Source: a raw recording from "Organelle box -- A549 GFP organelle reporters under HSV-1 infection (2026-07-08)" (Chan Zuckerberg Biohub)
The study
Live human A549 lung adenocarcinoma cells, each well carrying one GFP organelle marker, were left uninfected or infected with mCherry-tagged herpes simplex virus 1 (HSV-1) at MOI 3 and imaged by spinning-disk confocal. The collection allows organelles and cells to be compared with and without infection.

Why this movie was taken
It is one field of the uninfected control (well A1) for SEC61B, an endoplasmic reticulum marker. It was not chosen for what it shows and may be uneventful. Top left: GFP-SEC61B, maximum projection that may not span the full cell depth. Top right: label-free phase, one plane. Bottom left: virus mCherry channel, which reports infected cells, one plane. Bottom right: Hoechst (DNA), one plane. Seven frames at 0, 3, 6, 9, 12, 15 and 18 h after virus was added to the infected wells; no virus was added here. Scale 0.351 µm per pixel. Cells can move, divide or detach unseen between frames. Fluorescence is reduced in size, with gamma 0.7 and fixed contrast; the brightest parts can saturate. Bleaching, drift and focus are uncorrected.

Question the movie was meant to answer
Without virus, what happens over 18 h to cell number, shape, nuclei and the ER reporter's distribution and brightness, and is there any signal in the mCherry channel?

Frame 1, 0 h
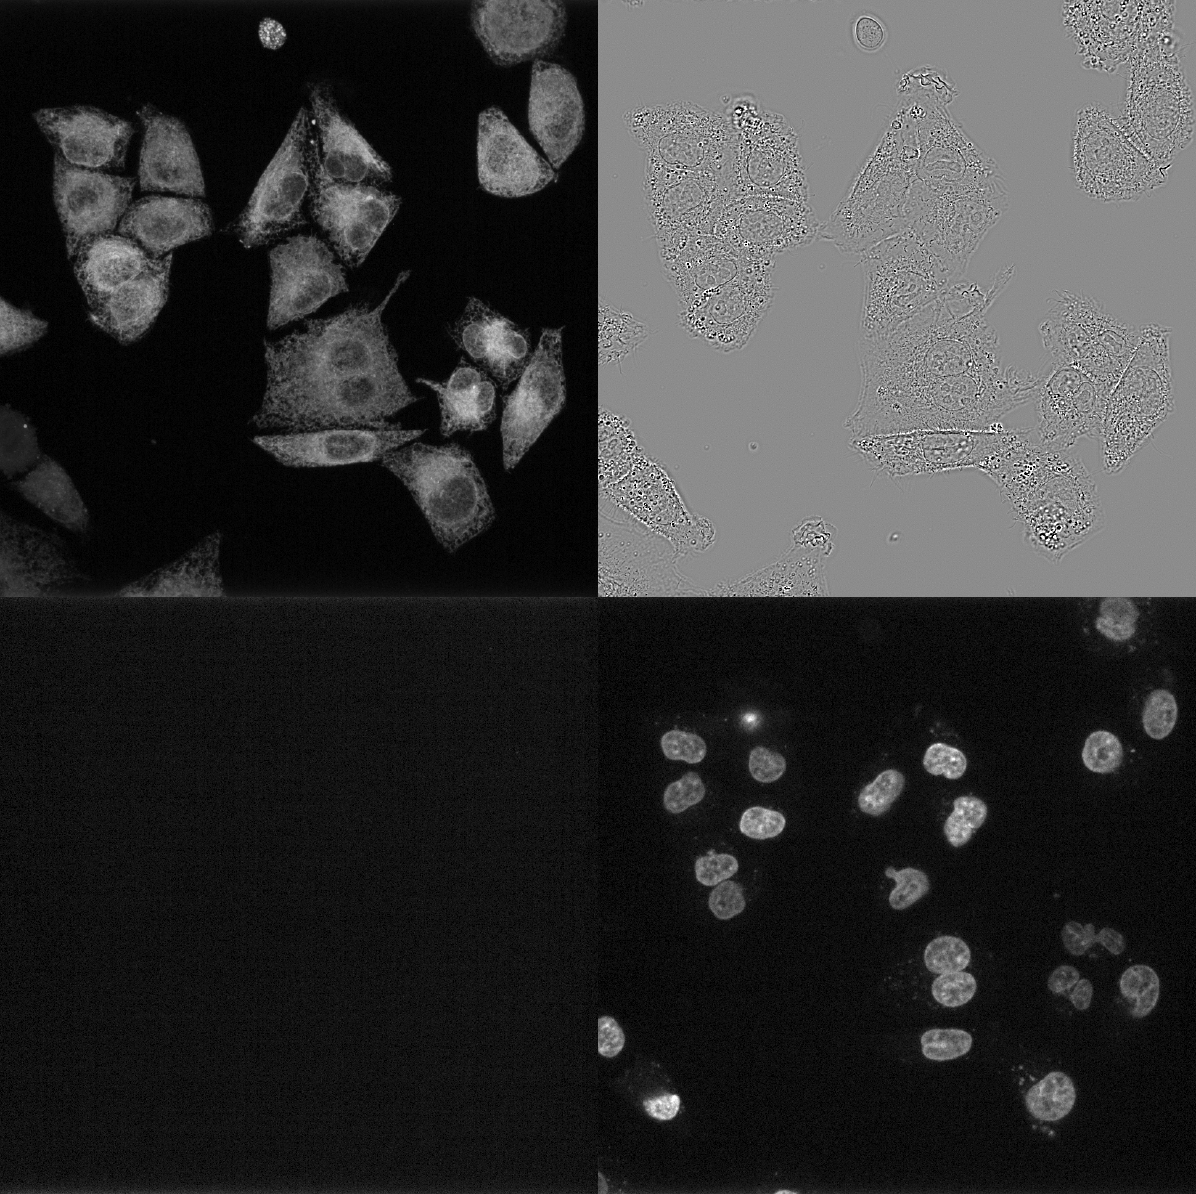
A549 cells are lung adenocarcinoma epithelial cells that grow as flat, adherent, migratory islands. SEC61B is a subunit of the translocon, the channel that carries new proteins into or across the ER membrane. Its GFP fusion therefore traces the ER, which is continuous with the outer nuclear membrane and spreads outward along microtubules. HSV-1 is known to remodel nucleus and membranes, so this uninfected well shows how far growth, movement and imaging alone change the cells.

At the start about two dozen cells are attached and spread in several loose islands, covering only about a third of the substrate. Their ER looks intact: SEC61B rims the nuclei, is densest beside them and thins to a lacy network at the cell edges. Reporter level differs between cells, probably through expression and thickness, with the dimmest cells at the lower left.

Many nuclei are smooth ovals with textured chromatin, but abnormalities already exist without virus. One large cell holds two nuclei. Two small, matching neighbours hold lobed or divided nuclei with about half the usual Hoechst signal and ER gathered between the parts, so they are probably sisters of a recent, imperfect division. The elongated cell beside them has a folded, two-lobed nucleus, and another nucleus carries a bleb. These suggest faulty divisions, common in cancer lines. A bright nucleus in a narrow lower-left cell is blurred on one side, so it may be tilted or condensing. The mCherry channel shows no cell-shaped signal.

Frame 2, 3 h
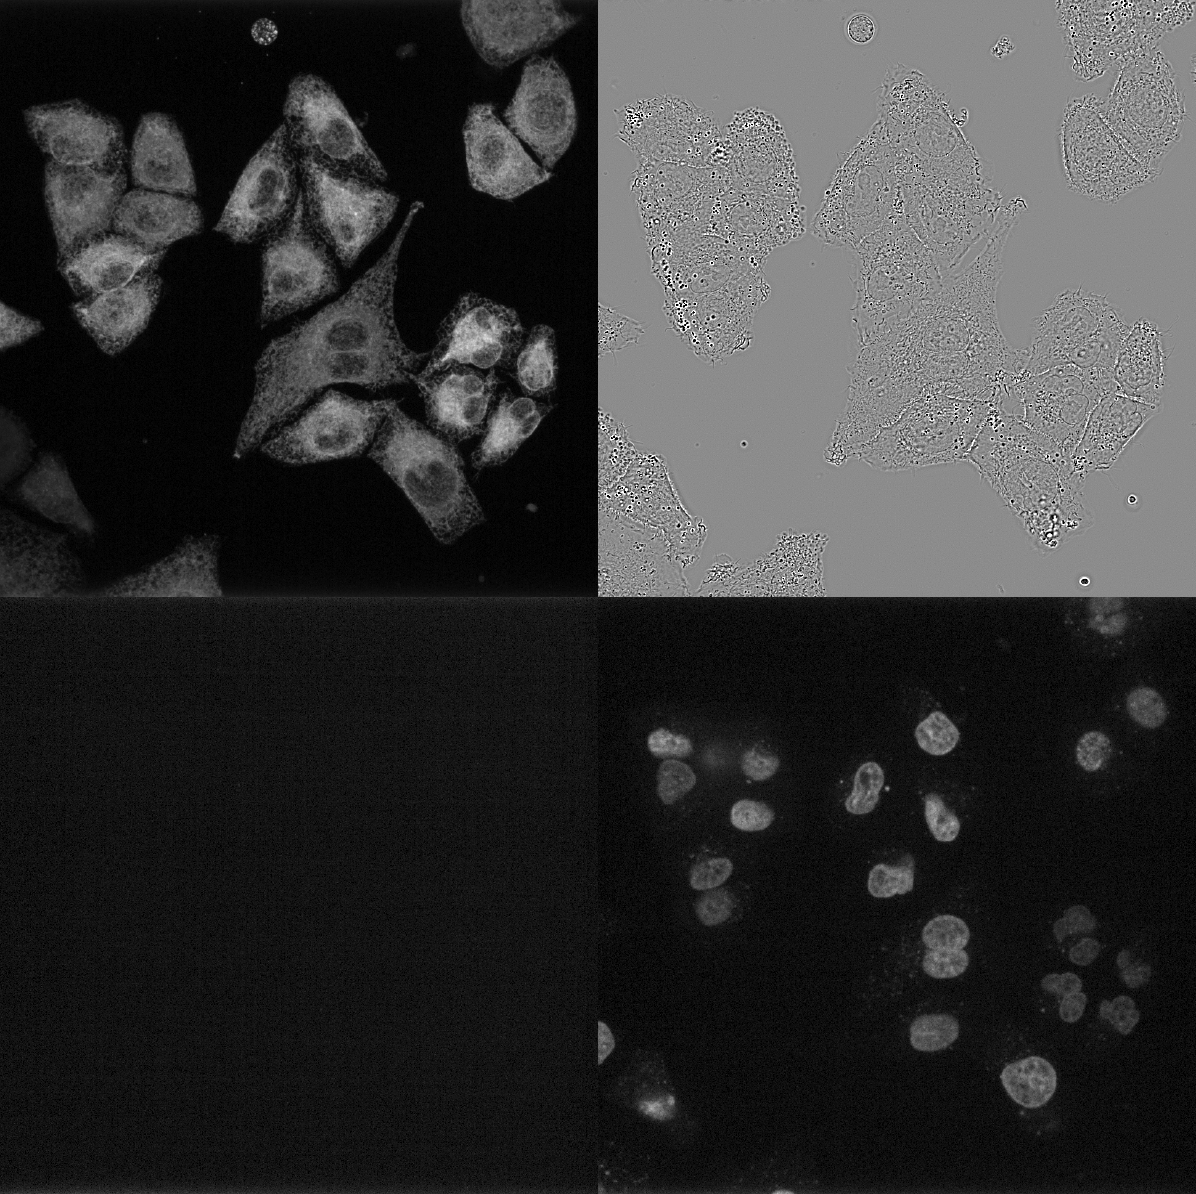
The uninfected cells keep dividing and migrating. The elongated cell at the right edge of the central island has been replaced by two small neighbours, so it most likely completed mitosis between frames. Each apparent daughter has a small, dim, lobed nucleus, with SEC61B rimming the lobes and dense beside them. This suggests ER membrane has re-enclosed the chromatin, perhaps around chromosomes that did not gather into one compact mass. The mother's nucleus was itself folded into two lobes at 0 h, so the irregularity may run in this lineage. The adjacent lobed pair looks the same, which supports a recent division there too. Its lobes persist after 3 h, so they are not a brief exit-from-mitosis stage.

Elsewhere, the binucleate cell has stretched into a long spindle with its nuclei pressed together, while the narrow cell below it has widened, probably through changing adhesion and protrusion. The ER follows these shapes and remains reticular. The bright lower-left nucleus has become a blurred, weaker patch inside an intact, attached cell, most simply because this thick cell has carried it out of the single Hoechst plane. mCherry shows no cell-shaped signal.

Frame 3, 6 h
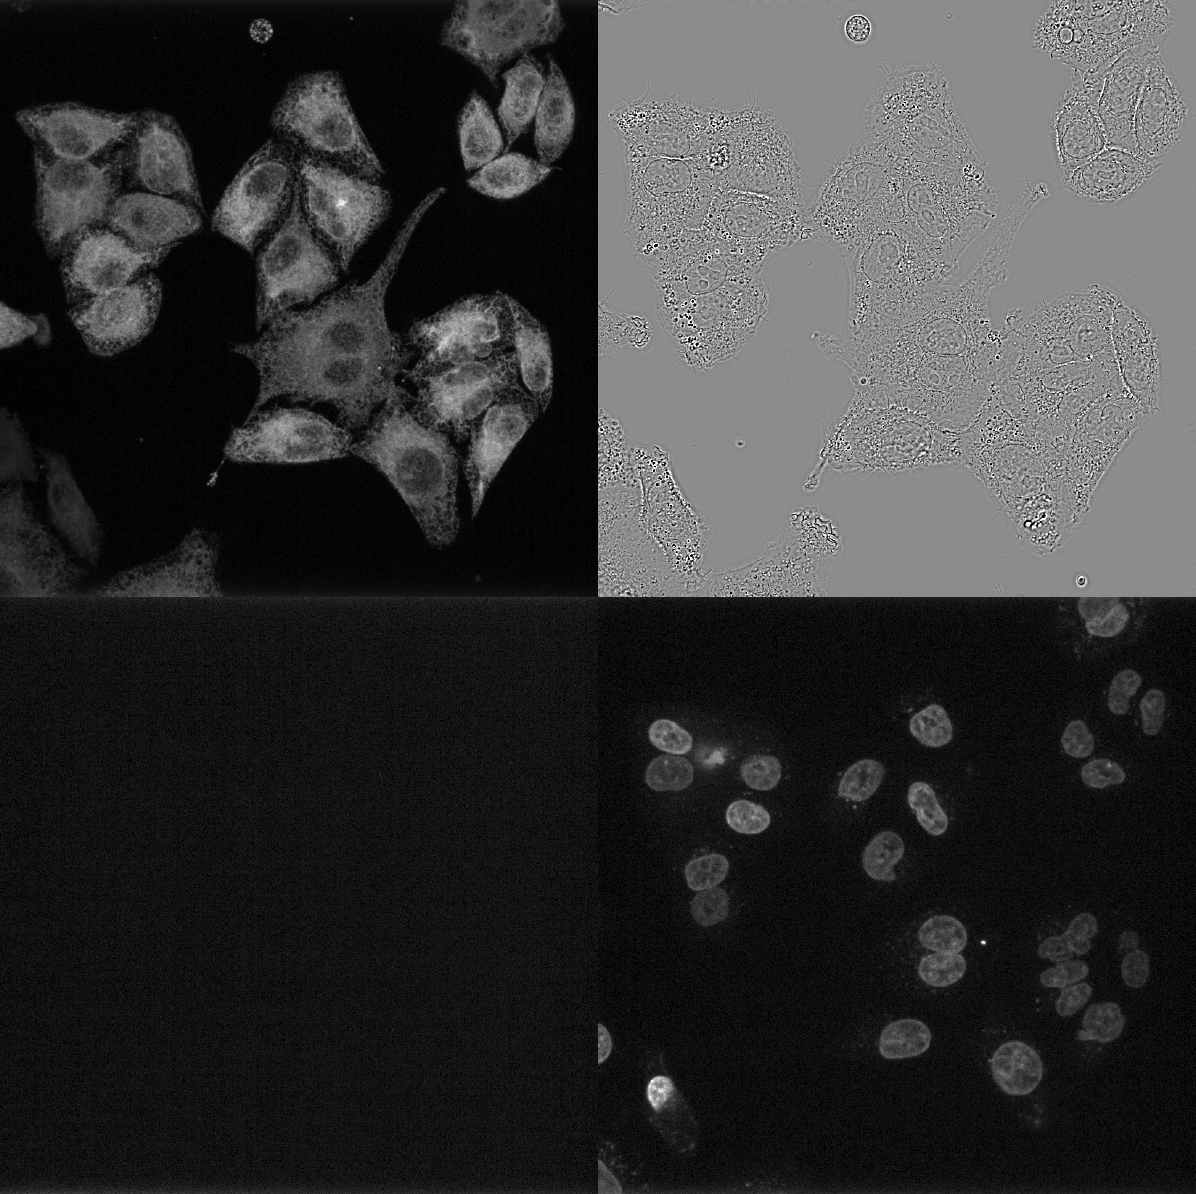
The uninfected cells keep proliferating. The two cells of the small upper-right group have become four smaller ones with smaller nuclei (about 120 µm² against 140 to 160 µm²), so both probably divided within this interval. Near-synchronous division could mean they were sisters, although mitosis itself went unseen. Each daughter has a single nucleus, two of them indented and two nearly smooth, so full lobing does not follow every division here.

In the right-hand cluster, the newer pair's nuclei have partly consolidated. One is now a larger body with a bleb, and the other an oval with a small extra part, while the older pair stays divided. Lobing may therefore be partly reversible as nuclei expand. These cells are also spreading, opening their SEC61B-labelled ER into a clearer peripheral network.

The binucleate cell has withdrawn much of its lower-left extension but keeps the opposite process. In one neighbour, a SEC61B spot beside the nucleus, present at 0 h and faint at 3 h, has enlarged to about 9 µm², perhaps a local ER stack or reporter aggregate that changes in size or packing. The lower-left nucleus is bright again but no smaller than at 0 h (about 110 µm²), so it has probably returned to the focal plane rather than condensed. mCherry remains blank.

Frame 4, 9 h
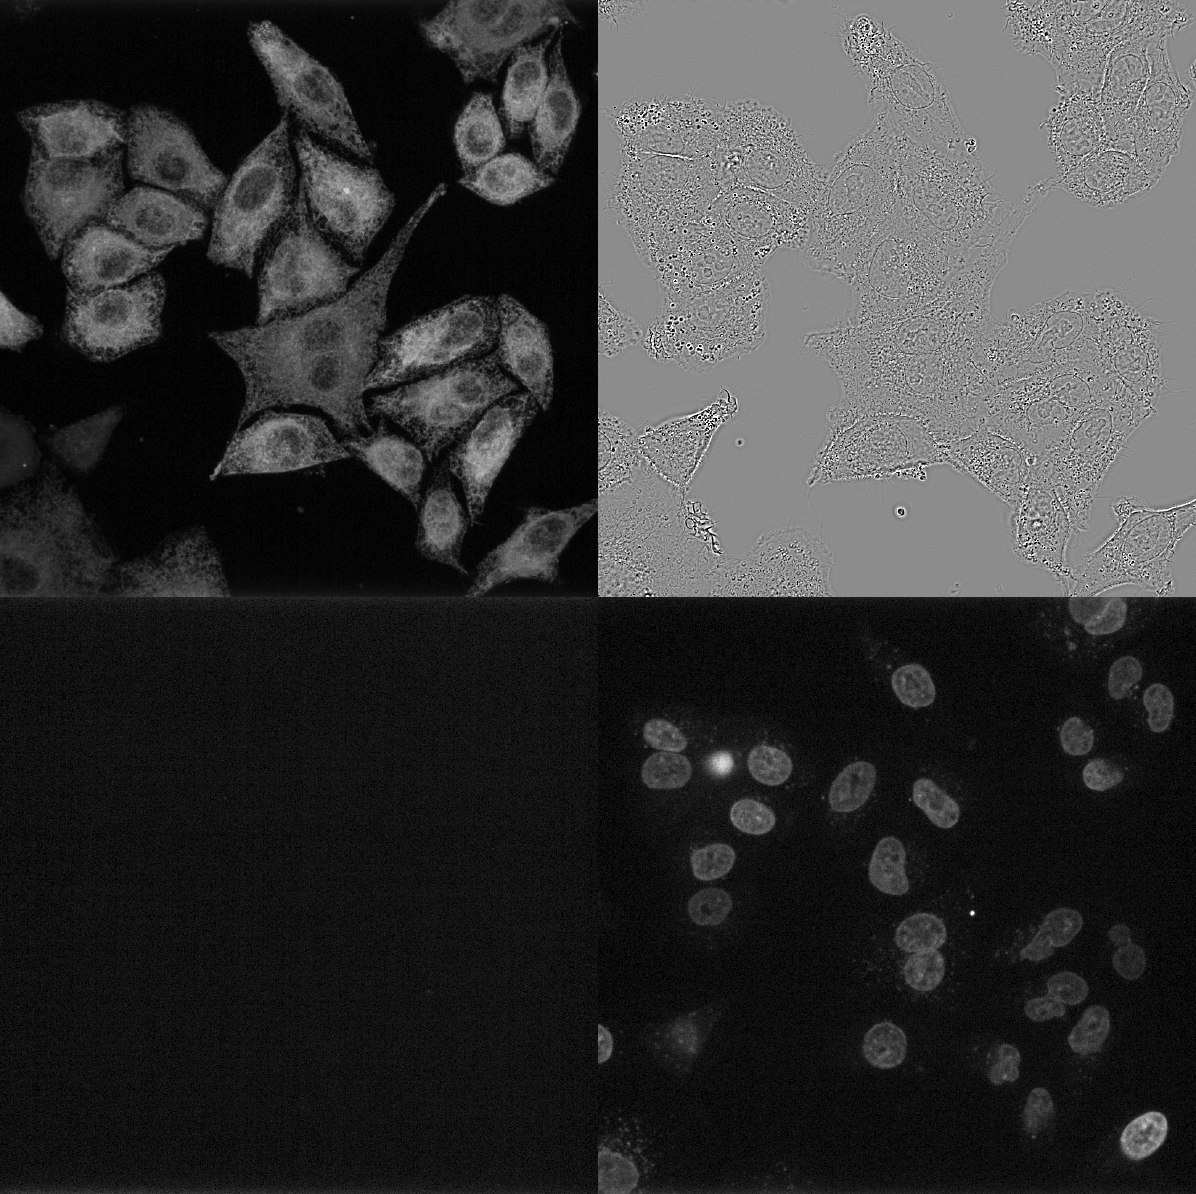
The uninfected cells are still dividing and moving. The large cell at the foot of the central island has been replaced by two small ones, each with a smaller, dimmer nucleus, so it very probably divided. A new cell has crawled in at the lower right, so rising cell number reflects immigration as well as division. Its nucleus is about twice as bright in Hoechst as its neighbours', perhaps because it was less exposed to earlier imaging, which would mean resident nuclei are bleaching. The topmost central cell has lengthened outward, and the left island now reaches its neighbour.

In the right-hand cluster, nuclear consolidation continues. One of the newer pair is now a nearly smooth oval, while its sister keeps a small extra part. The older pair has fewer, larger parts, supporting gradual recovery as nuclei expand, although rotation through one plane could hide lobes. SEC61B remains reticular and rims each part.

The neighbour's SEC61B spot has shrunk again, to about 4 µm². The lower-left cell has pulled in its tail and become a thick triangle, leaving a crumpled strip of material behind it. Its nucleus is only a diffuse glow, as at 3 h, so it has most likely left the focal plane again. mCherry remains blank.

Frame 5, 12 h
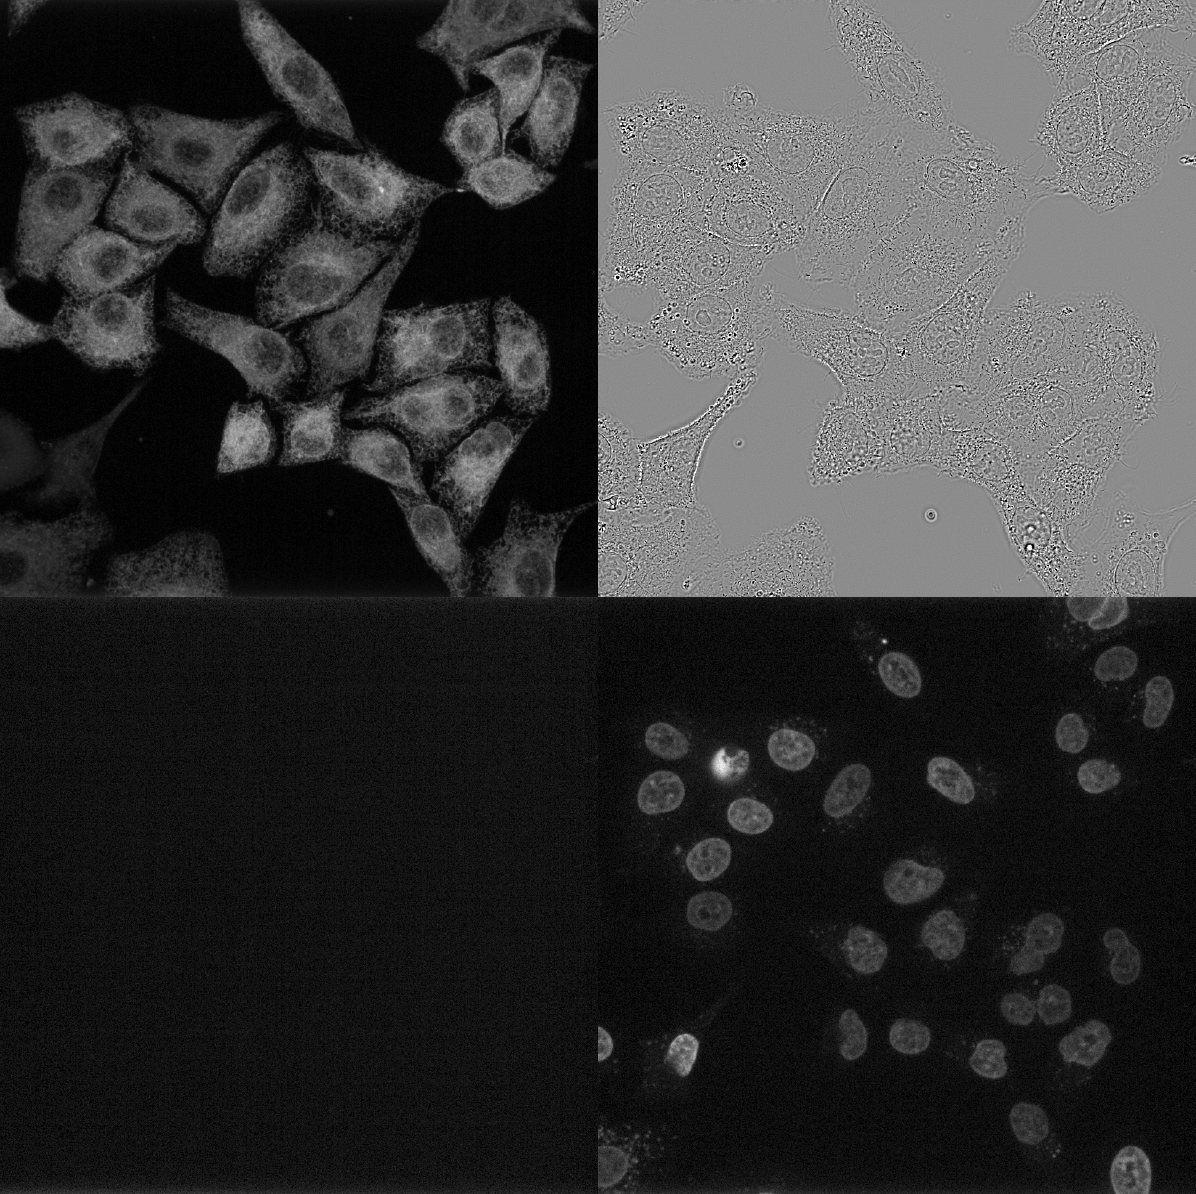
Cell number keeps rising without virus, as two cells in the central island have each become two. The cell at its foot very probably divided: two compact, SEC61B-bright cells with smaller nuclei (about 145 µm² each, against 208 µm² before) take its place. More unusually, the binucleate cell has been replaced by two mononucleate cells, each with its own ER network. One extends toward the left island and the other lies along the old upper-right process. A tetraploid mitosis with two poles, or the two halves crawling apart, could both produce this. Nuclei of similar size to before fit either route. The retained opposite orientation and flat, dim spread, unlike the compact new daughters beside them, slightly favour splitting.

The dim lower-left cell has spread and stretched a long process, bringing a compact, textured nucleus back into the focal plane. Nuclear recovery in the right-hand cluster has slowed, with several nuclei still bipartite. A bright, now irregular Hoechst body in the left island coincides with a small refractile cluster in phase and lacks an ER-marked cell of its own, so it is probably a dead remnant. SEC61B stays reticular and mCherry blank.

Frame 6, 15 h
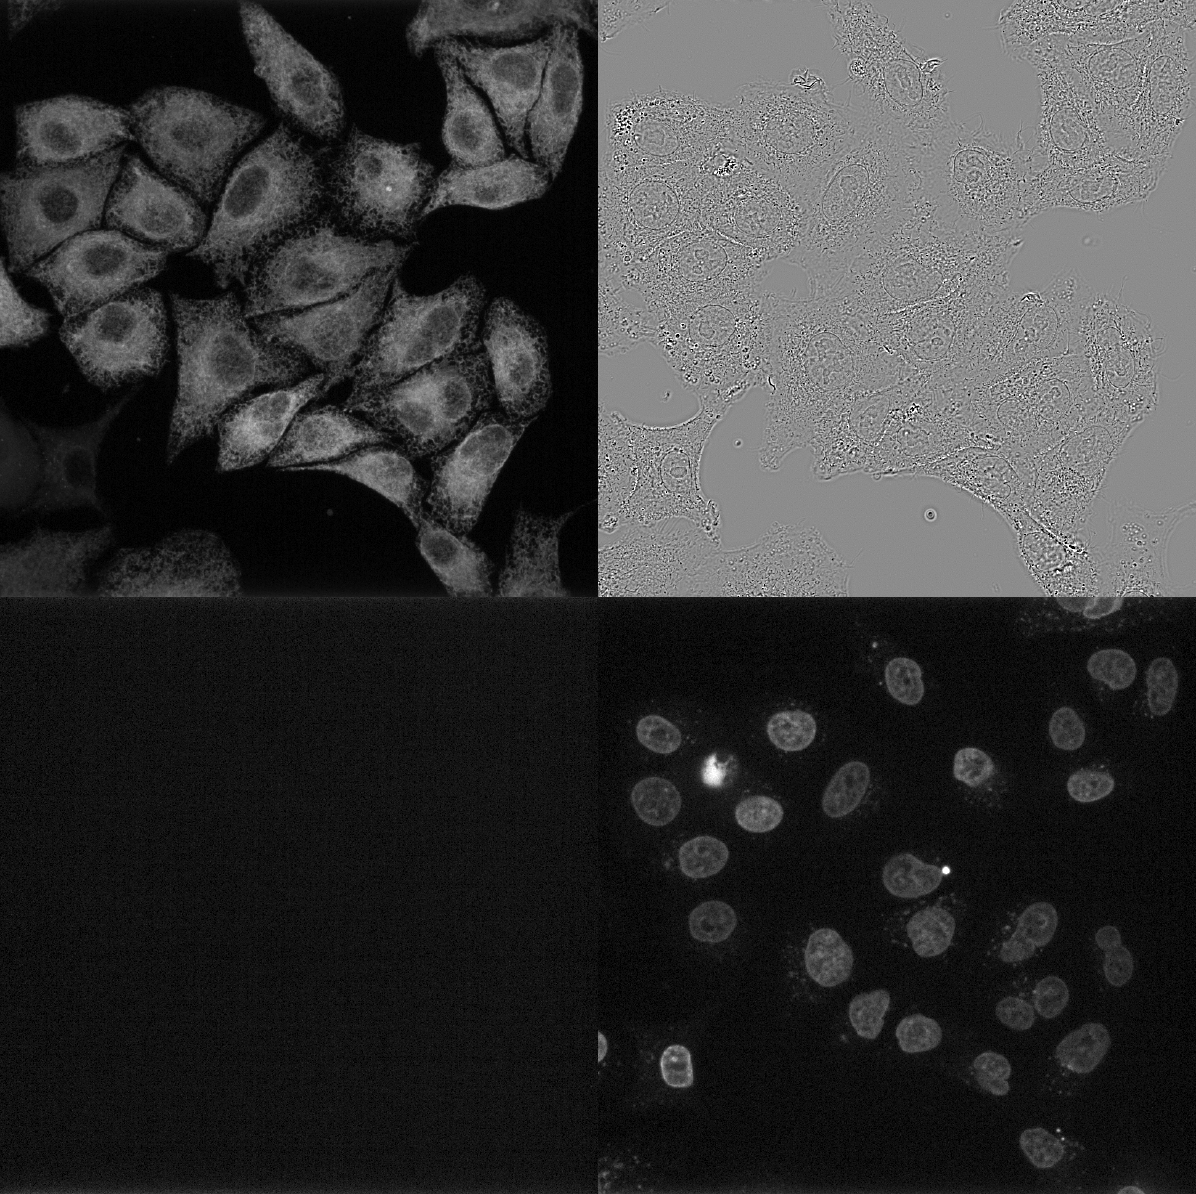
The uninfected cells spend this interval spreading and rearranging, with no clear new division. The two presumed daughters at the foot of the central island have flattened from compact blocks into tapered cells packed along the edge. Their nuclei have grown from about 145 to 175 µm² and their footprints by nearly half, yet their SEC61B signal per area has fallen only about a tenth. Simple thinning of a fixed ER would dim it more, so they may be adding ER, although a maximum projection does not measure total amount. One product of the former binucleate cell has broadened from a spindle into a triangle, nearly closing the gap to the left island. Its nucleus has enlarged by about a third, as in the new daughters, which keeps mitosis possible, though flattening alone could do this. The cell with the SEC61B spot has withdrawn its pointed process and rounded its outline, yet keeps the spot and a lacy peripheral ER.

Several right-hand nuclei remain bipartite, one more distinctly than before, so recovery is incomplete and perhaps not steady. A bright Hoechst speck beside a notched nucleus could be a micronucleus or debris. The dim lower-left cell keeps its long process and has broadened, with a sharply rimmed nucleus, so it is attached and spreading rather than dying. mCherry stays blank.

